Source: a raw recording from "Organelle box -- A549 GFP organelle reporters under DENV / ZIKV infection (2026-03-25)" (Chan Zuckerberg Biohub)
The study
Live A549 human lung adenocarcinoma cells, each well carrying one GFP-tagged organelle marker (NPM1, H2BC21, ACTB, SLC3A2 or G3BP1), were imaged in 3D every 6 h on a spinning-disk confocal, either uninfected (two wells), Dengue-infected or Zika-infected.

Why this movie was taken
It is one of 6 fields from the Dengue well C3 with the ACTB marker; 8 Zika and 15 uninfected fields share its layout and fixed contrast. Fields of one well may overlap and are not independent replicates. Nobody chose it for what it shows. Left: GFP-tagged ACTB, a marker for the actin cytoskeleton, as the archive's maximum projection, which may not span the cells' whole depth (reduced in size, gamma 0.7; the brightest parts can saturate). Right: one plane of label-free phase, reconstructed from brightfield. Four frames, at 0, 6, 12 and 18 h after the first; filming began a few hours after virus was added, dose not given. 0.353 µm per pixel. No channel reports which cells are infected. Cells can move, divide or detach unseen between frames. Bleaching, drift and focus are uncorrected.

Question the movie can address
Do GFP-actin signal, cell shape or cell number change over 18 h in a Dengue-exposed well, and does any change differ from uninfected wells?

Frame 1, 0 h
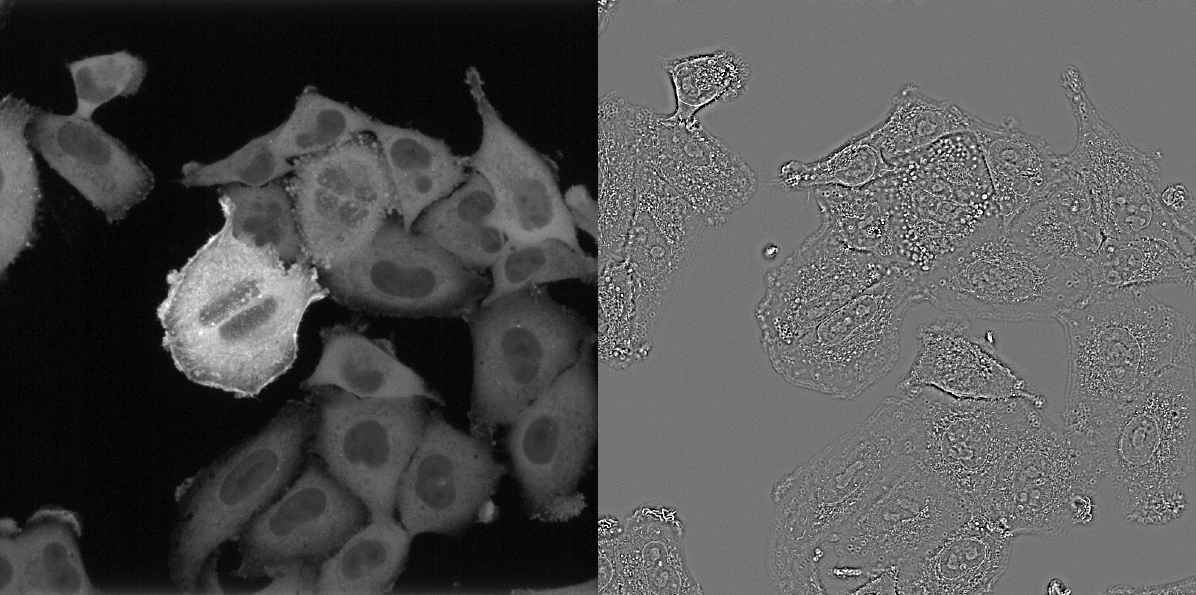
These A549 lung epithelial cells grow as flat, loosely joined islands, and the GFP-tagged ACTB they carry reports both soluble actin monomers and the filaments that shape the cortex, protrusions and cell contacts. Most cells hold a smooth cytoplasmic signal with darker nuclei, as expected when much of the tagged actin is diffuse. Filaments show best in one much brighter cell, or tightly apposed pair, where actin lines the free edge, forms fine fibres and surrounds two parallel elongated nuclei. That could be a binucleate cell or recent daughters. Its brightness probably reflects higher expression of the tag, and some cells at the island on the left, plain in phase, have almost no GFP, so expression clearly varies between cells.

Dengue enters by endocytosis and replicates on remodelled ER membranes; in other work, infection can alter actin and eventually kill cells. The movie asks whether such changes develop here.

A few hours after virus addition, most cells remain spread and attached, with blunt or tapered protrusions at island edges. One cell has about four nuclei or nuclear lobes, a rim of actin-containing blebs or vesicles, and many phase-dense granules. It may be stressed, but multinucleate cells also arise in uninfected A549 cultures, so this is no evidence of infection.

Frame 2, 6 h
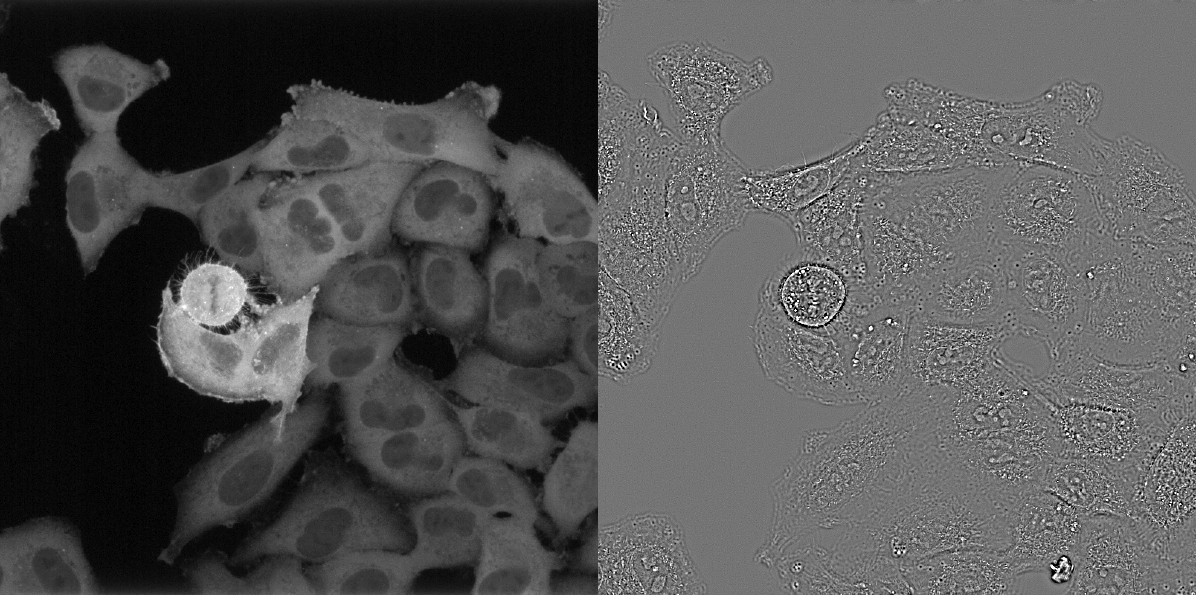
The brightly labelled cells are cycling: one has rounded up for mitosis, its cortex tightened into a sphere while actin-rich retraction fibres still tie it to the substrate. A narrow bar excluding GFP-actin across its middle is probably the metaphase plate seen edge-on. Two further nuclei lie in the bright spread area beside it, where there were two in total at 0 h. This favours two apposed cells at 0 h, one of which has probably since divided, over one binucleate cell, though unseen migration could also contribute.

The multinucleate cell has kept its lobed nuclei but lost most of its blebs and phase-dense granules and spread smoothly, so the earlier suggestion of stress is weakened. It may have been respreading after an abnormal division.

Elsewhere, cells have moved together, bridging the left and central islands and leaving a small gap between the upper and lower groups. Diffuse GFP-actin looks broadly similar. Nothing here points to Dengue-driven actin collapse or widespread cell loss.

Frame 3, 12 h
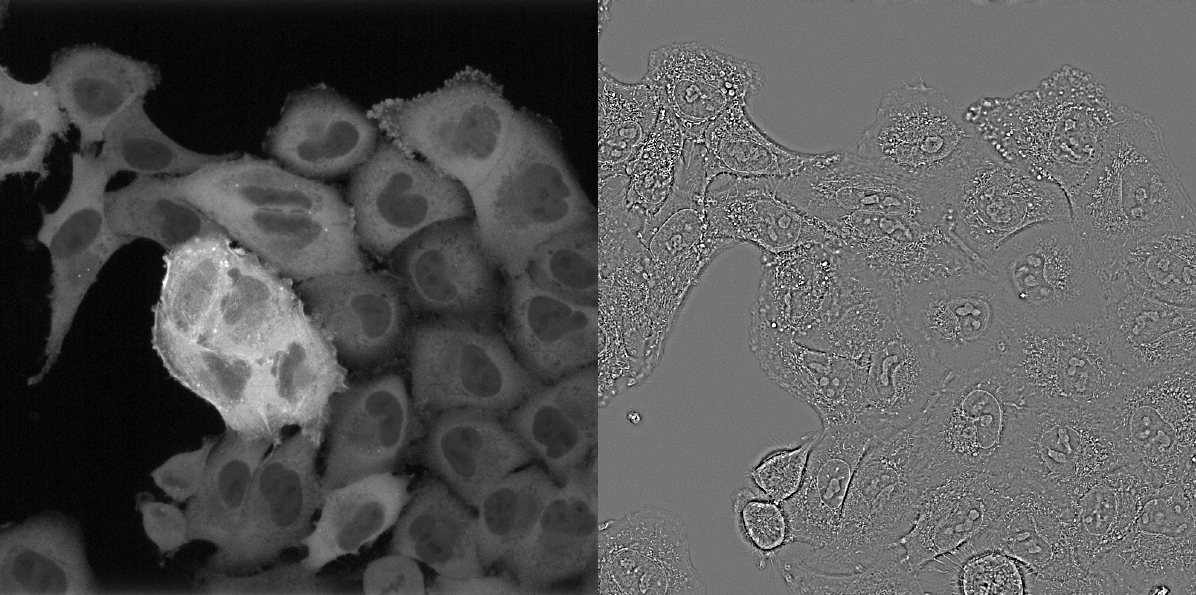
The bright mitotic cell has most likely finished dividing and its daughters have respread: the round cell with retraction fibres is gone, and the bright cluster now holds four nuclei instead of two plus a mitotic figure. Actin has reassembled into fibres, a dense free edge and seams between the nuclei, as expected of cells rebuilding adhesions and contacts after mitosis.

Below the cluster, two small, compact cells sit side by side, probably recent daughters not yet flattened, although early detachment would look similar. Another cell has rounded at the lower border, and an uneven central bar that excludes GFP-actin makes mitosis likely. The central gap has closed. Close to where the multinucleate cell lay, a cell or tight pair of similar GFP brightness holds two long parallel nuclei split by a thin line. It may be the same cell, but its identity is unsure.

One cell at the upper free edge carries a rim of actin-containing blebs. If it is the cell stretched along that edge at 6 h, its blebbed side has drawn back by roughly 25 µm, so the blebs may reflect edge retraction. Several nuclei are kidney-shaped. Zika replication vesicles can cluster on one side of the nucleus in A549 cells (PMC13288479), but indented and lobed nuclei were already present at 0 h and occur in uninfected wells, so they are no sign of infection. Most cells remain spread, with diffuse GFP-actin retained, so there is still no widespread cytopathic effect.

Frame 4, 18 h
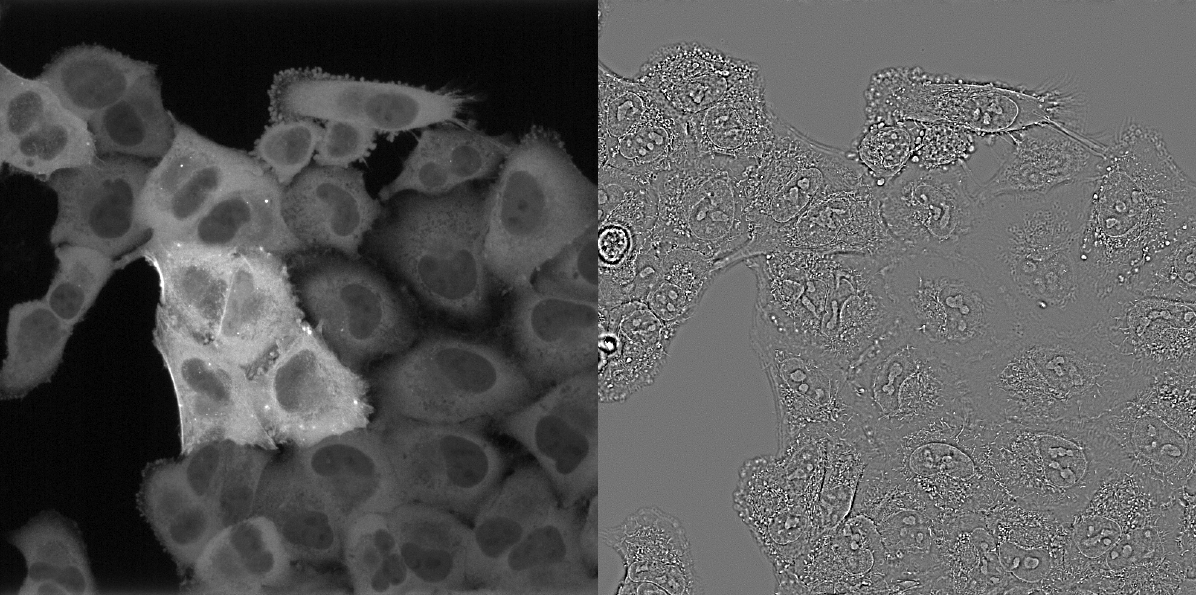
The island keeps proliferating and rearranging, with GFP-actin retained. The compact pair below the bright cluster is gone and spread cells occupy its place, which favours daughters that flattened over early detachment. The rounded cell at the lower border is also gone; close to its place lies a cell with several clustered nuclear lobes, so that mitosis may have ended abnormally, although a neighbour could have moved in. In the left island, two small abutting cells replace one long tapered cell and are probably its daughters.

The bright cells still hold four nuclei but together have spread from about 2,900 to 3,900 µm². A smooth actin bundle now runs along their concave free edge, probably under myosin tension. A dimmer, beaded strip separates two of them; its GFP stays far above that of bare substrate, so the contact may be loosening or ruffled, but no open gap is shown.

At the upper edge, an elongated cell carries blebs at one end and retraction fibres at the other, where a thin tether still reaches toward a neighbour. If it is the blebbing cell from 12 h, its nucleus has moved about 30 µm away from that neighbour, so the blebs now probably mark its leading end. Two small, spiky cells beneath it lie where one larger cell sat at 12 h and may be its daughters.

Two dense round bodies at the left margin lack clear GFP and could be dying untagged cells or debris. No widespread cytopathic effect appears by 18 h, and infection is unconfirmed.

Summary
A549 cells use actin filaments to spread, grip the substrate, stay joined and round up for division; diffuse GFP-ACTB outlines the cell bodies, while filaments show best in the brightest cells. At 0 h the cells form loose, mostly well-spread islands. By 6 h a bright cell has rounded for mitosis, tethered by actin-rich retraction fibres, and neighbouring islands have joined. By 12 h it has most likely divided: the bright cluster holds four nuclei, with actin rebuilt at free edges and contacts, the central gap has closed, and another cell is probably in mitosis at the lower border. By 18 h the cluster has spread further, to about 3,900 µm² from 2,000 µm² at 0 h, and a smooth actin bundle, probably under tension, borders its concave edge. A compact pair seen at 12 h has probably flattened, other small pairs look like new daughters, and an elongated cell with blebs and retraction fibres lies at the upper edge. Division, migration and spreading therefore dominate what is visible; two dense round bodies at 18 h are possible but unproven deaths.

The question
This movie answers partly. Cell shape changes at every interval, but mainly through spreading, crowding and mitosis (6, 12 and 18 h). By rough count, cells with GFP-visible nuclei rise from the mid-twenties at 0 h to the high thirties at 18 h; division contributes, but migration into view may too. Tagged cells cover about 50% of the field at 0 h and 69% at 18 h. Typical GFP-actin outside the brightest cells is almost flat (median grey 72, then 69), so no collapse is seen. Three uninfected fields from two wells behave alike: cover rises from 33 to 53%, 35 to 79% and 70 to 92%, and median GFP stays between 61 and 74. They also contain mitoses, very bright cells, lobed or multiple nuclei and bead-like or blebbed edges. Two more fields of this Dengue well fall in the same range (cover 53–56% to 73–80%, median 62–68). No difference from uninfected wells is therefore apparent, but with few fields, different starting densities and only one Dengue well, a small effect cannot be excluded. Infection is unconfirmed, so the lack of damage could mean low infection, too short a time, or tolerance of the virus. In another, endothelial-like line, Dengue disrupted actin more at 3 days than at 1 day (PMC2930870).

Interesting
1. GFP-ACTB brightness seems to persist through division: the bright group goes from two nuclei to four (0–12 h), all still bright at 18 h. Contiguous groups of very bright cells also occur without virus, so this is not a Dengue effect. It suggests a heritable expression difference, perhaps tag copy number. Moderately confident; sort bright and dim cells, genotype them and follow the clones.

2. Multilobed nuclei may arise from faulty mitosis. At 18 h a cell with clustered nuclear lobes lies near where a cell was rounded at 12 h. Low confidence in the link, and lobed nuclei are also seen in uninfected wells; image chromatin and membrane every few minutes, and compare lobing in uninfected and dengue-antigen-positive cells.

3. The elongated cell at 18 h, blebbed at one end with retraction fibres at the other, may be advancing with its blebbed end, though retraction or stress could also cause blebbing. In melanoma cells, migration on a single large bleb was studied under confinement (PMC8253594); many small blebs on a flat, open surface may work differently. Low confidence, because its movement is unseen; use minute-scale imaging, myosin inhibition and a death reporter.

